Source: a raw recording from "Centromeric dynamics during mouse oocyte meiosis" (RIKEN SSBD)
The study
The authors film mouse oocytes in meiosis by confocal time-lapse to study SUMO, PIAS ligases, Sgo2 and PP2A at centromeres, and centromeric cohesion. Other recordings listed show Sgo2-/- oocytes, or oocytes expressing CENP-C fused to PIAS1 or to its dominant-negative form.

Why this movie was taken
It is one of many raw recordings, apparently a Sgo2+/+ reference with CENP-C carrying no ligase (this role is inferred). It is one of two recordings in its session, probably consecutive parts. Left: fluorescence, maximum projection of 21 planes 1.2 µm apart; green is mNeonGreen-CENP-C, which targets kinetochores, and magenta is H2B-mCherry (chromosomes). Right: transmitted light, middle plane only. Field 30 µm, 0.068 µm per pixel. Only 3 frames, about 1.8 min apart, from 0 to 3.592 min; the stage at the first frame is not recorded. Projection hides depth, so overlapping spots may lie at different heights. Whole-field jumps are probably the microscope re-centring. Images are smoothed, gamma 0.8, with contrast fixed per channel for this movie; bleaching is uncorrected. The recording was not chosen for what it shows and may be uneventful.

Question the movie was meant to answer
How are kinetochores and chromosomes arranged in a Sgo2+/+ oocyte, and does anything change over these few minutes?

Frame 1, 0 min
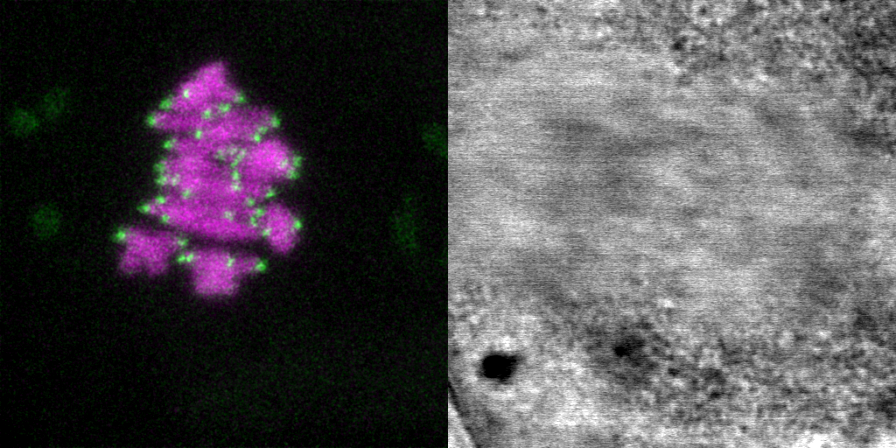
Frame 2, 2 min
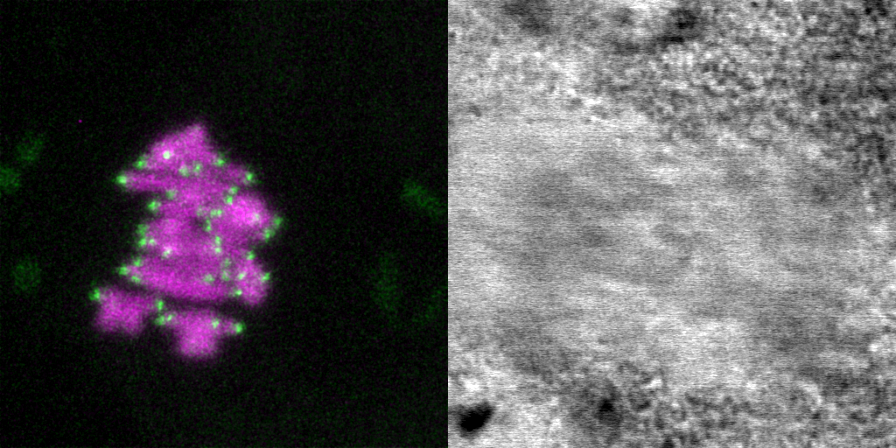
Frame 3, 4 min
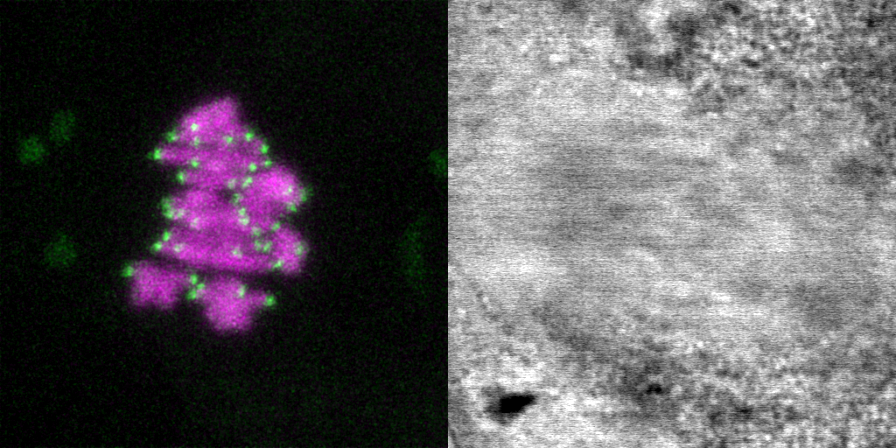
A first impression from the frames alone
Faint extra-chromosomal patches in the CENP-C channel where spindle poles would be expected. Seen: diffuse patches, each about 2 µm across and much dimmer than kinetochores, lie on both sides of the plate, roughly 24 to 27 µm apart, with no H2B signal. They persist in all frames and largely follow the shared drift. Known: mouse oocyte spindles lack centrioles, and clustered microtubule-organising centres form their broad poles. Inference: these could be those centres, bound weakly by CENP-C or its mNeonGreen fusion. Autofluorescent or fluorophore-trapping vesicles or lysosomes near the poles are an equally plausible explanation. If real, they would mark the spindle axis without a tubulin label.

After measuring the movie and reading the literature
Faint CENP-C-channel glow marks oocyte spindle poles
In four of five mouse egg cells with fluorescently tagged kinetochores, a much fainter glow also appears on both sides of the chromosomes where the spindle's ends should be, but what carries that glow was not tested.

The tests that would identify this signal cannot be run here: no oocyte has a pole or tubulin label, lacks mNeonGreen, or carries the free tag. One oocyte, with PIAS1(dn)-CENP-C, shows no patches in 112 frames. Its background is higher, and my sensitivity test gave no output, so the absence is neither firm nor dismissed.

The mouse oocyte builds its meiotic spindle without centrioles, gathering many microtubule-organising centres into two poles. In this movie, tagged CENP-C lights the kinetochores, and much dimmer patches lie on both sides of the chromosomes.

The patches are real. All 3 frames show three on the left and two or three on the right, 6.6-10 robust SD above background and absent from the H2B channel. The detector finds nothing in red. When the field jumps by up to 58 pixels they stay beside the chromosomes within about 0.7 µm, and the groups stay 25.3-25.8 µm apart. All 15 detections lie within 30 degrees of the plate normal. The projection hides depth and may merge patches, but cannot create green-only patches that move with the chromosomes.

Two-sided patches occur in 4 of 5 oocytes. In the long Sgo2+/+ movie they appear in 216 of 243 frames, and 1,082 of 1,103 pairs are on the same side or opposite. In that one oocyte scattered fragments become two caps, later arcs, and the patch axis is within about 25 degrees of the anaphase axis. Signal is weak in its frames 1-15 and 46-60. The Sgo2-/- oocyte shows an opposite pair in only 92 of 319 patch frames, and the PIAS1-CENP-C oocyte in 50 of 75, without preference for its plate normal.

The fragment-to-pole sequence resembles Cep192-marked organising centres in PMC4501430. I infer spindle-pole structures (about 90%), probably organising-centre material (about 70%).

What carries the signal is untested. Green-only arcs favour the fusion over autofluorescence, but overexpressed protein could partition non-specifically into pole material. So the location is supported, while weak binding by CENP-C is not shown. A fall near anaphase onset in one oocyte is confounded by pole movement and the chromosome mask.

The record mentions none of this, and the source paper could not be read. The nearest paper opened, PMC8586017, places CENP-V at chromosomes, organising centres and poles in mouse oocytes; PMC13679647 describes mNeonGreen-CENP-C at kinetochores only, in the passages read. What remains new is pole-located signal in a CENP-C channel, if it is the fusion. Pericentrin co-labelling, with uninjected and free-mNeonGreen oocytes, would decide.

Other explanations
1. Overexpressed fusion or freed tag partitioning non-specifically into pole material: same place and shape, fits the faintness; not excluded, about 30%. 
2. Autofluorescent or dye-trapping vesicles or lysosomes gathered at the poles: for, blob-like shape in the main movie and no control without mNeonGreen; against, green only and consolidation into opposed caps and arcs in the one oocyte where it was followed. About 20%. 
3. Tagged protein carried from kinetochores to poles: an abstract reports dynein-driven transport of other kinetochore proteins (PMC3030593); moving particles were not tested; about 10%. 
4. Stray chromosomes: excluded in the main movie by the absence of H2B; the off-plate object in the PIAS1(dn) movie is H2B-positive. Some late detections in the PIAS1 movie could be of this kind, since its chromosomes scatter. 
5. Noise, bleed-through from red, display or centring artefact: disfavoured by persistence, shared motion, sign and red-channel tests; <2%.

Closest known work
Nearest opened: PMC8586017 (passages): CENP-V-GFP lies on chromosomes, at MTOCs and is enriched at spindle poles in mouse oocytes; same kind of dual location, but a different, microtubule-binding protein. PMC4501430 (passages): Cep192-marked MTOCs fragment, then merge into two poles; same sequence, different label, CENP-C not reported in the passages read. PMC13679647 (passages): mNeonGreen-CENP-C in mouse oocytes with a free-mNeonGreen control, described at kinetochores; no pole signal in the passages read, videos not seen. PMC7253481 and PMC12214816 (passages): mouse oocyte kinetochore and spindle work; no CENP-C pole signal in the passages read. PMC10987117 (abstract only): RNF20 at centromeres and poles. PMC10156168 (abstract only): CENP-C with BUB-1 recruits PLK-1 in C. elegans oocytes. PMC8024892: not open. Left as new: faint pole-located signal in the channel of a CENP-C fusion in mouse oocytes, if it comes from the fusion.

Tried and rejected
Noise, red bleed-through, imaging drift and stray chromosomes were rejected for the main movie. Projection: a maximum projection over about 25 µm of depth hides height, may merge patches and shorten or tilt the pole axis, and lets tilted poles leave the stack; it raises background but cannot by itself make localised, green-only patches that move with the chromosomes. No frame averaging was used; excerpting cannot explain the long movies, but three frames cannot show dynamics in the main one. Single z-planes were not available. A first script failed and was rerun. A synthetic-patch sensitivity test gave no output, so the PIAS1(dn) absence is neither dismissed nor firm. The anaphase drop was left unresolved. The plate-normal test failed for PIAS1-CENP-C (53, 74, 12); its scattered chromosomes make that axis poor, which is my reading and not a test.

